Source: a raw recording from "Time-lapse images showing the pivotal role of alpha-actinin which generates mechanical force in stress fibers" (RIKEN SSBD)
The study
The authors use mouse C2C12 myoblasts expressing either an shRNA against all four isoforms of the actin crosslinker alpha-actinin (knockdown) or a non-targeting shRNA. The collection holds confocal movies of stress fibers, FRAP of GFP-actin, and 4-hour phase-contrast movies of sparse cells on glass or 2.3 kPa polyacrylamide gel.

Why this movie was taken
It is one of several control recordings in the single-cell migration assay, for comparison with knockdown cells and between substrates. Live cells expressing the non-targeting shRNA were seeded sparsely on fibronectin-coated glass and grown overnight. Single panel; grey is phase contrast, with no fluorescent marker (Nikon BioStation IM, 37 C, 5% CO2). 25 frames, 10 min apart, 0 to 240 min; 0.441 µm per pixel, field 353 x 265 µm. No stimulus or drug is recorded. Seven focal planes 2 µm apart were recorded; one is shown per frame, and the choice changes at frame 17 (160 min), so a focus or halo step there is from processing. Contrast is fixed, so bright halos may clip; drift and background are uncorrected. Whole-field brightness changes are probably instrumental, and stationary blurred rings or shading probably optical or out-of-focus material (both inferred).

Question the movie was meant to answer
How, if at all, do control cells on glass move and change shape over 4 hours?

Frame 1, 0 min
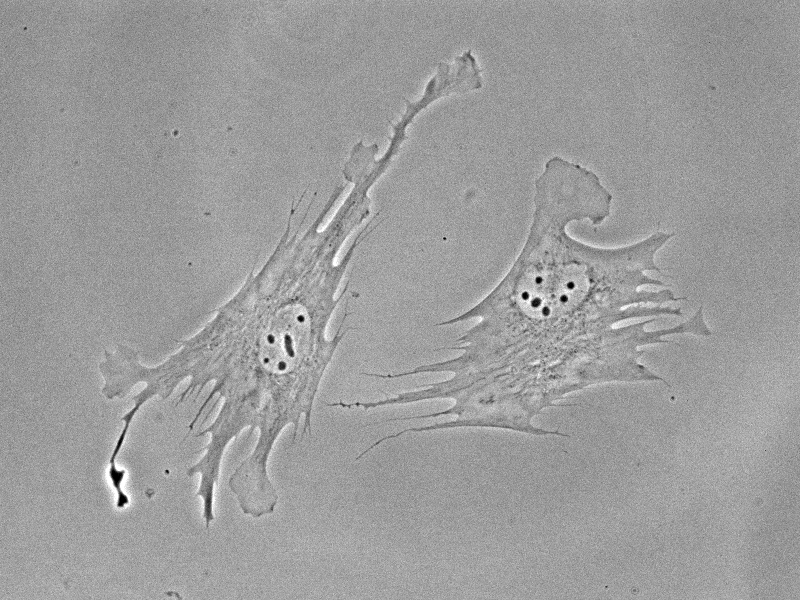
Two C2C12 myoblasts lie side by side with their nuclei about 120 µm apart, so each still moves largely on its own; but the neighbour's longest side fiber already ends only about 8 µm from the elongated cell's edge, so they can meet early. In such mesenchymal cells, actin polymerisation pushes out thin lamellipodia, integrins grip the fibronectin, and myosin II pulls on stress fibers that alpha-actinin crosslinks. Movement requires one end to advance while adhesions elsewhere let go. These control cells keep their alpha-actinin, and on stiff glass adhesions usually grow strong, so the recording sets the baseline for how far such cells travel and how they reshape.

Both cells are already flat, adherent and probably under tension: their edges curve inward between pointed anchorage sites, and faint streaks run along the cell bodies, consistent with actin bundles though unlabelled. Each has one pale nucleus with several dark nucleoli and granular organelles around it, so both look like interphase, unfused cells.

The elongated cell has no single front; it carries small fans at the tip of a long process and on several other arms, along with a phase-dense, beaded tail that may be a poorly released rear or attached debris. Its neighbour is more polarised, with one broad, smooth lamella beyond the nucleus, while thin fibers trailing from its sides suggest earlier retraction. One frame cannot show which protrusions are advancing.

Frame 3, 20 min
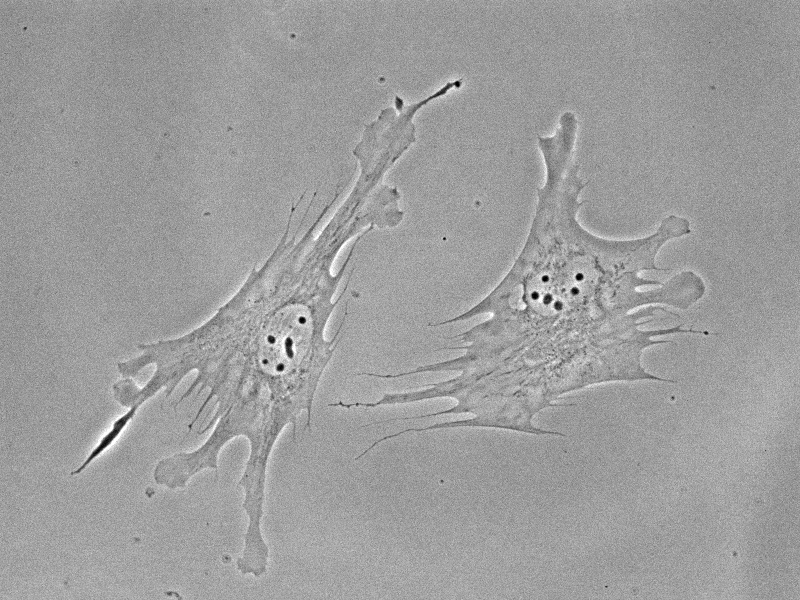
Both cells test the substrate in many directions at once, but only one body moves: over 20 min protrusions turn over at their edges while the elongated cell's nucleus stays put, whereas its neighbour's glides steadily away from the elongated cell, about 5 µm in all.

In the elongated cell, the fan at the end of the long process collapses into a thin, phase-dense strand, as expected when adhesions fail and the membrane thickens as it recoils. Fresh fans spread further back along the process. At the opposite end, one lobe advances roughly 25 µm and narrows into a stalk, while the spike beside it shortens and then regrows as a lobe. The beaded tail rounds up by 10 min, then becomes a taut spindle; that reshaping favours a loosely attached cell extension over debris.

The neighbour's broad lamella narrows into a longer, forked arm, so it was not a stable front. Spikes across the nucleus from its trailing fibers swell into rounded lobes, on the side toward which the nucleus moves. The trailing fibers hardly change, so their anchorage probably limits this glide. By 10 min a phase-pale vacuole opens against the rear of its nucleus, and more than one lie there by 20 min; ruffling cells often take in fluid this way, though its origin was not seen.

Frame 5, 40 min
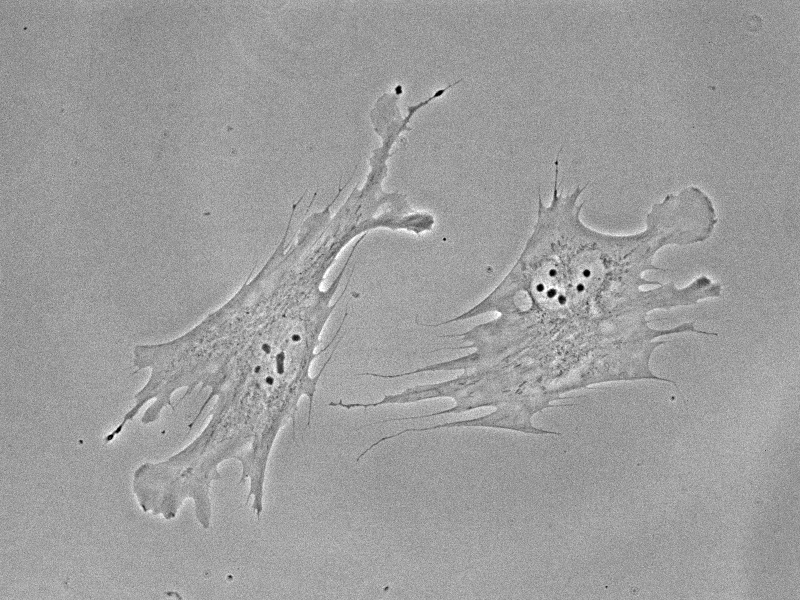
Both cells now concentrate protrusion into fewer fans, but their nuclei are out of step. The elongated cell's nucleus, still until now, sets off about 6 µm toward a broadening lobe. Its neighbour's continues its glide by about 3.5 µm toward an enlarging fan until 30 min, then almost stops although that fan keeps growing.

In each cell a rival arm fails. The elongated cell's long stalk balls up at its tip by 30 min and ends about 25 µm shorter, while the adjacent lobe spreads. The neighbour's forked arm condenses, then recoils about 30-35 µm, leaving a beaded retraction fiber. Probably its grip failed under myosin tension; membrane and actin may then feed the surviving fan, but timing alone cannot prove that.

New fans remain vulnerable: the elongated cell's side fan widens, then folds into a phase-dense finger, and one of its neighbour's lobes starts narrowing. The elongated cell's beaded tail shortens by about 20 µm, supporting a cell extension. The neighbour's trailing fibers still hold, which probably helps to stop its nucleus. Beside that nucleus, the pale vacuoles round up, touch, and by 40 min form a single one about 8-9 µm wide, as if they had fused.

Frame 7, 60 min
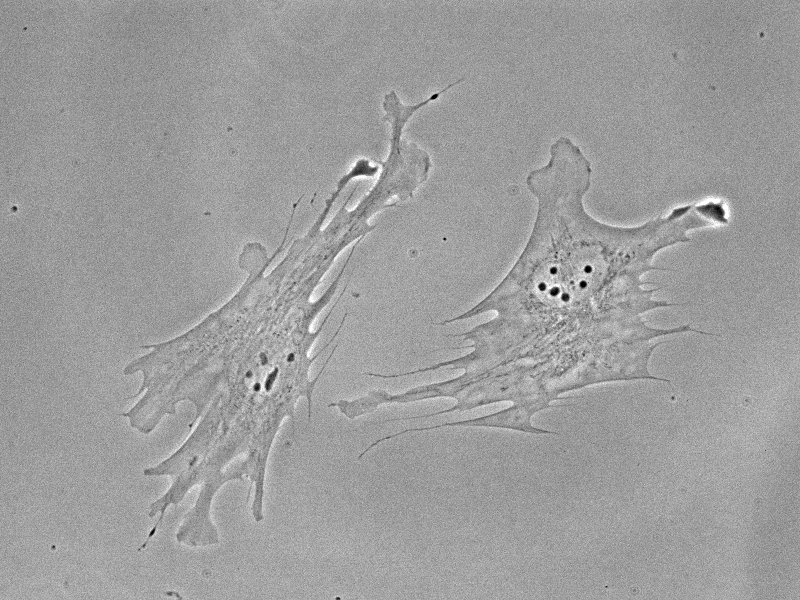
Neither cell has settled on a front: the winning fans of the last note collapse and sites that had failed protrude again, so that apparent concentration was temporary. The neighbour's large fan still spreads at 50 min, then by 60 min thickens into phase-dense clumps, probably as adhesions fail and myosin pulls its edge back. Its recoiled arm regrows about 20-25 µm along the line of its retraction fiber, and a lobe spreads near the end of a trailing fiber. Retained fibers thus seem to act as adhesive routes for renewed protrusion as well as anchors; its nucleus moves only 1-2 µm. The pale vacuole beside it disappears between 50 and 60 min, so it emptied, shrank or collapsed quickly.

The elongated cell's nucleus moves another 5-6 µm toward the end with several lobes, and it also loses most of its pale contrast while the neighbour's keeps its own; that difference favours real flattening or a change in height of this nucleus over a general focus change. There the broad fan breaks up, leaving a beaded strand, while an adjacent lobe widens into a new fan. That strand suggests the original beaded tail, now gone with lobes near its base, was also a collapsed protrusion. Toward the long process, the dense finger withdraws as a fan spreads nearby, showing fast, local turnover.

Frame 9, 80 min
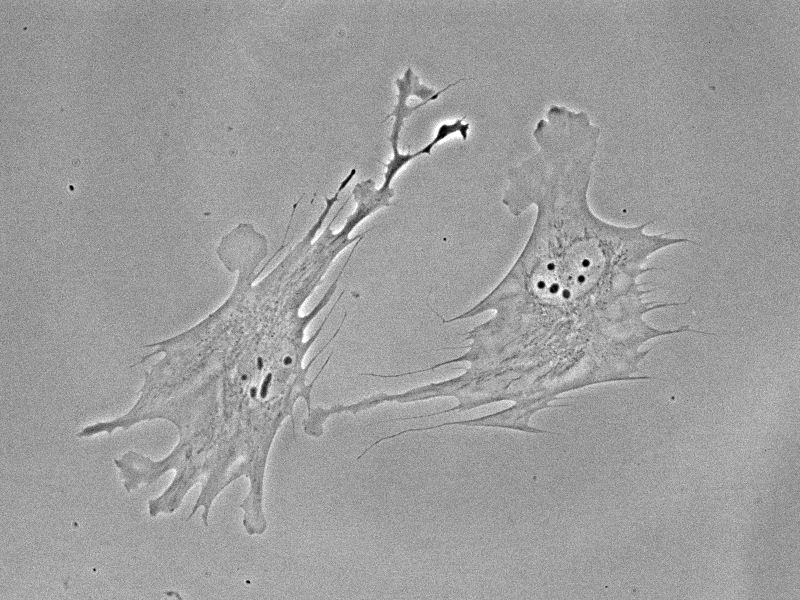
The neighbour now shows its most sustained bias so far: its regrown arm broadens into a lamella that advances about 14 µm and adds a side lobe, while the clumped rival arm recoils roughly 20 µm by 70 min, leaving fine spikes. Its nucleus shifts only about 2 µm toward the new lamella, so probably most of the body is still held by its remaining anchorages. It also pulls itself out the opposite way: the lobe beside the trailing fibers creeps some 14 µm on a thinning stalk and by 80 min appears to touch the elongated cell. Neither cell visibly recoils, but they may no longer be independent.

The elongated cell is still polarised to no single end. The fan along its long process stretches into an arm by 70 min, then condenses into a dense strand. Toward the lobed end, one fan collapses, while another reaches out about 20 µm and narrows to a spike. Only the side fan grows steadily, roughly doubling in width. The nucleus moves about 3 µm toward the lobed end.

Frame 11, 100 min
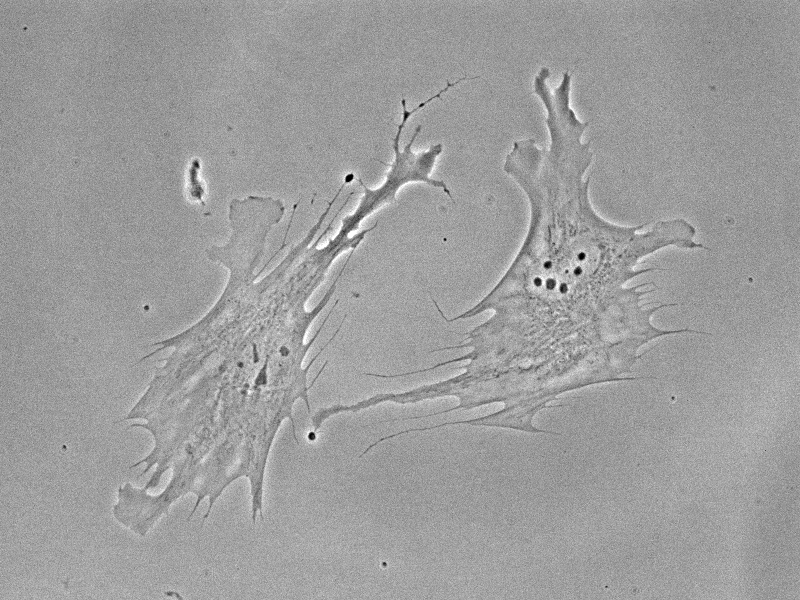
The elongated cell reverses its slow shift: its nucleus moves about 4-5 µm back toward the long process, undoing part of its earlier travel. As it turns, its nucleoli change within one 10-min step: the rod seen at 90 min is a triangle with a drawn-out tip by 100 min, another is drawn thin, and the one nearest the lobed end fades to pale fragments at the nuclear edge. That suggests strain on the nucleus, though nothing here measures it.

At the lobed end, one arm recoils about 20 µm by 90 min, and another extends, then shrinks to a spike, leaving one broad lobe beside a row of spikes. On the opposite side, the side fan advances about 12 µm. Loss of grip at one end probably lets tension draw the body the other way. The long process's outer branches collapse to beads and strands by 90 min, yet a fan near its base spreads and extends back outward by 100 min.

The neighbour keeps its bias: its lamella advances about 16 µm but splits into two prongs, and its nucleus follows by 2-4 µm. A new lobe spreads along an anchored spike across the nucleus, again suggesting retained adhesions support protrusion. Its contacting tip condenses into a bead, possibly contact inhibition, though untouched tips fail similarly; the stalk persists.

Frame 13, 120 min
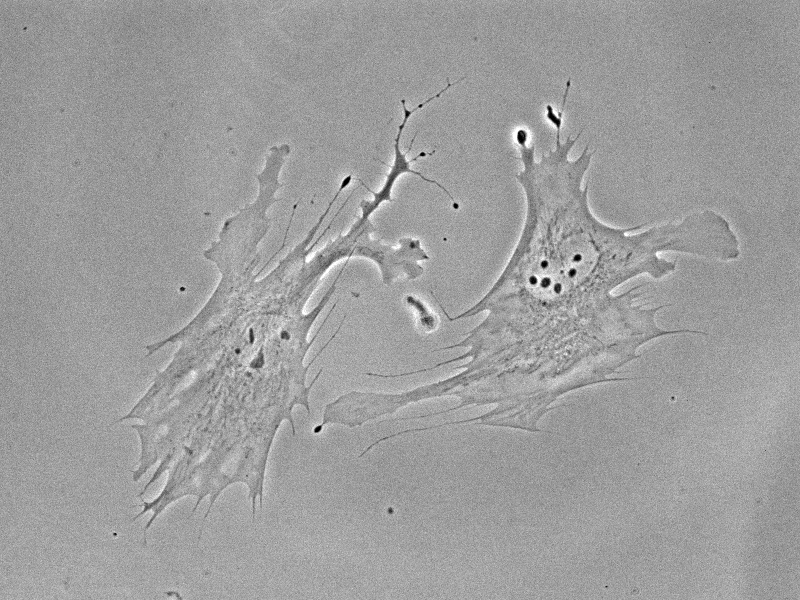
The neighbour loses its bias, and the elongated cell's reversal becomes sustained. By 110 min the neighbour's two-pronged lamella recoils about 30 µm, leaving a phase-dense clump on a fiber; its side lobe spreads briefly, then balls up by 120 min. Meanwhile an arm on its flank advances about 20 µm and widens into a fan, yet the nucleus moves only about 2 µm, and not toward that fan.

The elongated cell's nucleus moves steadily, about 6-7 µm toward the long process, as the last broad lobe at the opposite end narrows and collapses to spikes. The side fan advances some 23 µm while narrowing, and a fresh fan bursts from the base of the long process, whose outer part condenses further. Losing grip at one end while two protrusions pull at the other probably shifts the force balance.

The neighbour's contacting stalk regrows a broad lobe toward the elongated cell, which weakens lasting contact inhibition as the reason its tip collapsed.

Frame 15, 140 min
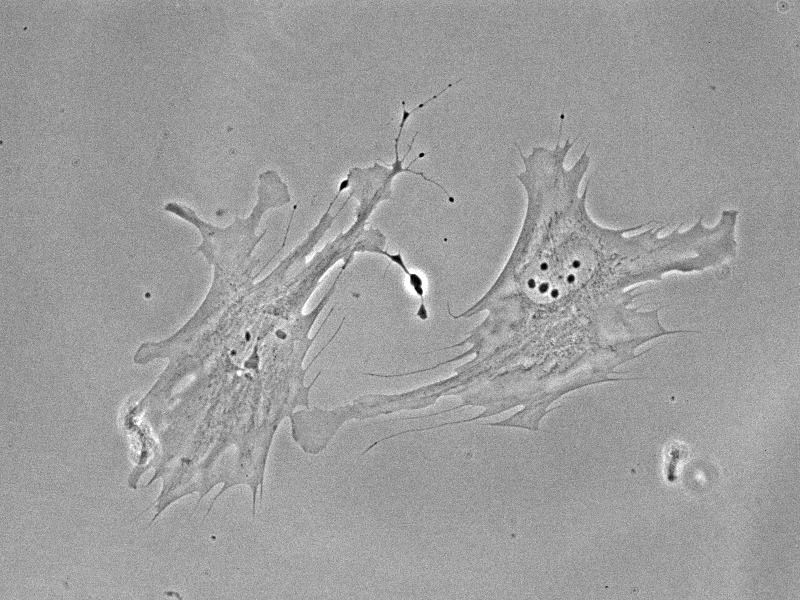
The elongated cell's reversal stalls as one of the protrusions thought to pull it folds up, so the last note's "sustained" was premature. The fan from the base of the long process thickens into a dense crescent by 130 min, then into a beaded strand, as expected if adhesions fail under contraction. The process itself spreads a fresh sheet beside its dense shaft, so collapse there is local. The side fan also swaps leads: its tip recoils as a round lobe spreads beside it, then that lobe shrinks to a finger while the first site regrows. The nucleus shifts only about 2 µm, and not toward the process.

The neighbour takes its dense clumps back in as a broad edge re-forms at their base, probably recycling membrane and actin. Its flank fan stops advancing. Its stalked lobe advances about 14 µm to abut the elongated cell without visible recoil, further weakening contact inhibition; its nucleus moves only about 2 µm.

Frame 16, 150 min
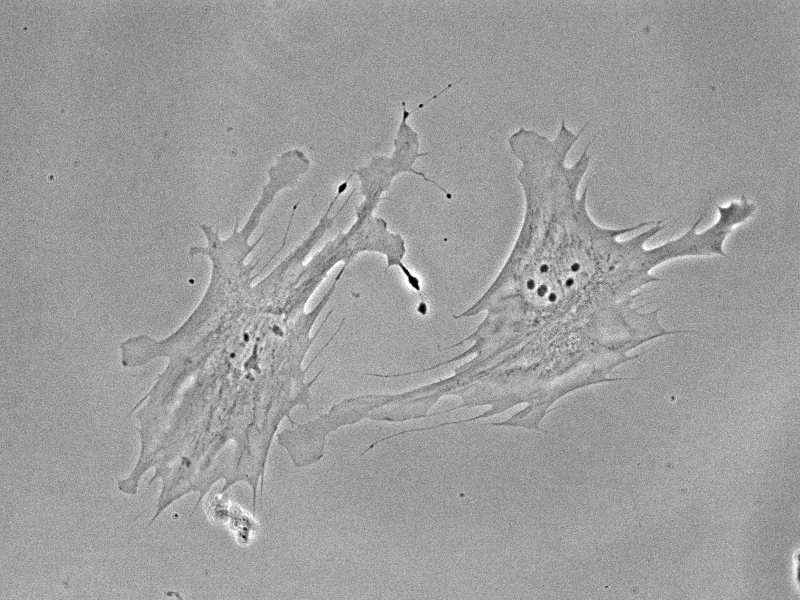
The elongated cell rebuilds protrusions along the tracks of those it lost. Lamella re-spreads roughly 20 µm out along the long process's collapsed strand and takes up its inner branch point, while the fan at the base regrows about 10 µm along its own strand and takes up the thickening nearest the cell, though both dense beads beyond it remain. Beads on the long process persist too. This strengthens the idea that retraction fibers stay adhesive and guide new actin-driven spreading; in spreading fibroblasts, integrin adhesions along filopodia likewise lengthen when a lamellipodium overruns them (PMC4167701). Its side fan has now resolved to one arm: the round lobe lengthens some 14 µm as the rival finger withdraws.

The neighbour shows the opposite on its flank. That fan's tip reaches a little further, but the arm narrows sharply and its end thickens, probably losing adhesion under contraction. Its broad edge, re-formed where the clumps were, advances about 10 µm, and its stalked lobe slides on along the elongated cell's border without visible recoil.

Neither nucleus moves beyond about 2 µm, so even vigorous protrusion is not displacing the cell bodies, probably because opposing anchorages balance it.

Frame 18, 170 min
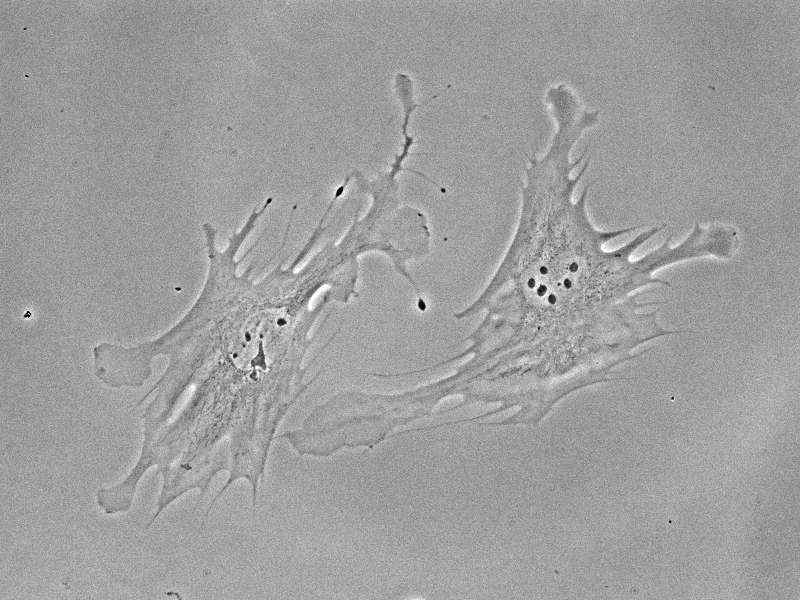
The elongated cell abandons the side arm that had just won out. By 160 min its tip balls up into a dense knot, and by 170 min the arm has recoiled about 23 µm to a thin spike, probably because adhesions failed under myosin tension. At the same time, two lobes on the opposite side and lobed end each reach out about 13 µm. The long process advances from its tip, where a round lobe extends about 14 µm even as the shaft behind it condenses. Its base fan spreads about 10 µm and takes up the nearer of its two beads by 160 min, leaving the outer one on a fiber.

The neighbour's broad edge forks by 160 min; one prong then withdraws and the other advances about 17 µm. Its flank arm re-flattens into a fan, so my suggestion of adhesion loss there was at most temporary. The stalked lobe broadens back along its stalk while still touching the elongated cell.

Neither nucleus moves more than about 2 µm; their sharper look follows the focal-plane change. Opposing protrusions probably still balance.

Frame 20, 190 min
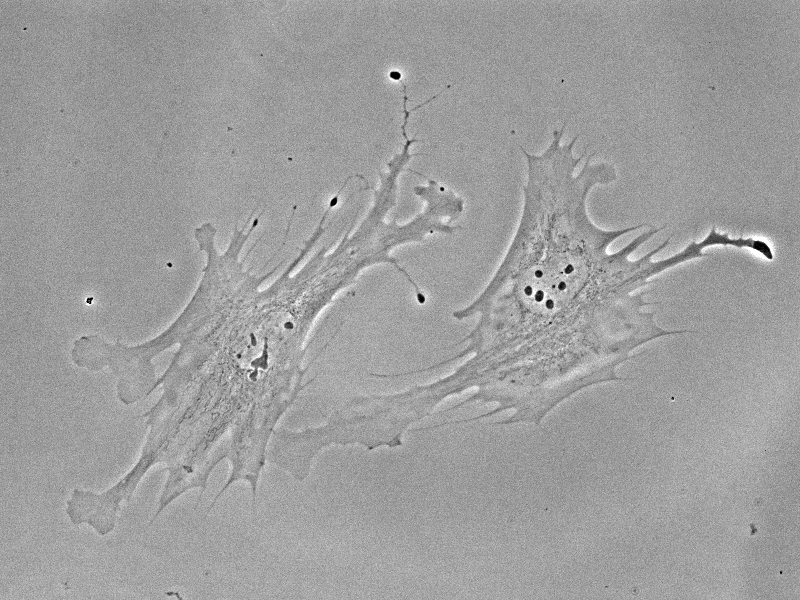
Both cells lose grip on their outermost extensions, while spreading continues at other sites. The neighbour's advancing prong condenses by 180 min and recoils about 20 µm to spikes by 190 min, although a small lobe opens beside its base. Its flank fan first reaches about 14 µm further, then collapses into a dense strand with a rounded tip, so the re-flattening in the last note was only a reprieve. Probably adhesions failed under myosin tension as the arms thinned.

The elongated cell's long-process tip likewise balls up, leaving a beaded strand. Its base fan advances about 15 µm but is carved into a hooked arm that reaches a persistent bead. That fan also grips: a speck that had lain fixed on the glass comes under its edge by 180 min and is hauled about 7 µm toward the cell body by 190 min, as expected if surface adhesion couples it to rearward actin flow or contraction. The two lobes away from the neighbour advance roughly 10-14 µm, one dividing.

The neighbour's stalked lobe slides about 10 µm further along the contact, possibly overlapping the elongated cell's edge, again without recoil. Its nucleus shifts 2-3 µm away from the failed prong, while the elongated cell's moves about 2-3 µm: lost anchorage still yields little net travel.

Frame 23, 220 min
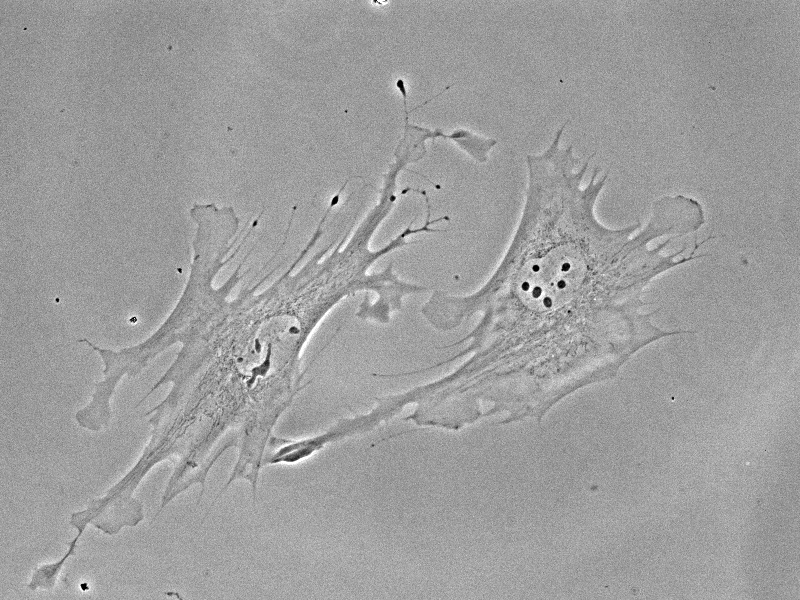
Contraction now wins at the cell contact. The neighbour's stalked lobe thickens at its touching edge by 200 min and spreads thinly again by 210 min. By 220 min it has shrunk to a taut, phase-dense strand whose tip still appears attached. This weakens my earlier case against contact inhibition, although untouched arms also collapse.

Elsewhere the cells still trade protrusions. The neighbour's flank strand recoils about 27 µm by 200 min, then a fan spreads beside its base, while a spike facing the elongated cell swells into a lobe and advances some 15 µm. The elongated cell sends lamella along a beaded retraction fiber toward that lobe, reaching and apparently absorbing the bead, which again suggests the fibers guide spreading.

Its hooked arm collapses to beads, and the captured speck rides some 13 µm further toward the cell body, so this arm pulls inward as it fails. Yet both ends extend more than 30 µm in opposite directions, each thinning to a dense neck that probably won't hold. Both nuclei move only about 2 µm, consistent with balanced opposing pull. Inside the elongated cell's nucleus, the triangular nucleolus joins the small one at the lobed end by about 210 min, in a bulge of the nuclear edge. In other cells fused nucleoli take hours to round up (PMC6879204), so a branched shape fits a recent fusion.

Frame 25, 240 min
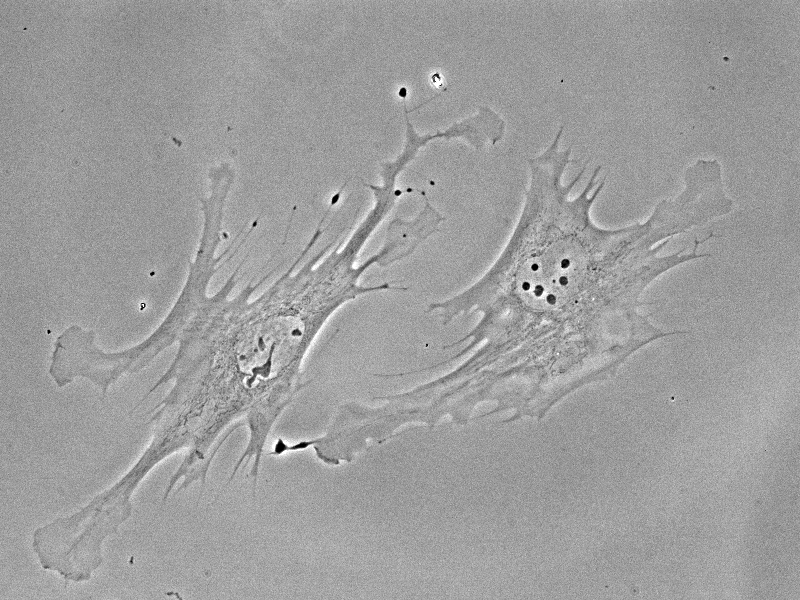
Both cells end the movie still spreading in several directions, with each nucleus shifting less than about 2 µm. The elongated cell's two outermost tips condense by 230 min, yet lamella advances along their necks and opens into fans at both ends by 240 min. My doubt that those ends would hold was thus only half right: tip collapse did not end outgrowth.

The neighbour's stalk behaves alike: broad lamella advances roughly 40 µm along it, while a dense knot stays tethered at the contact. Where the cells' other facing protrusions nearly met, both collapse to spikes by 230 min, consistent with contact inhibition, but the elongated cell spreads a fan toward the neighbour close by, so any inhibition is local. The neighbour's flank fan also advances about 15-20 µm.

Over four hours, these controls reshape vigorously without committing to a front, probably because opposing adhesions balance myosin tension.

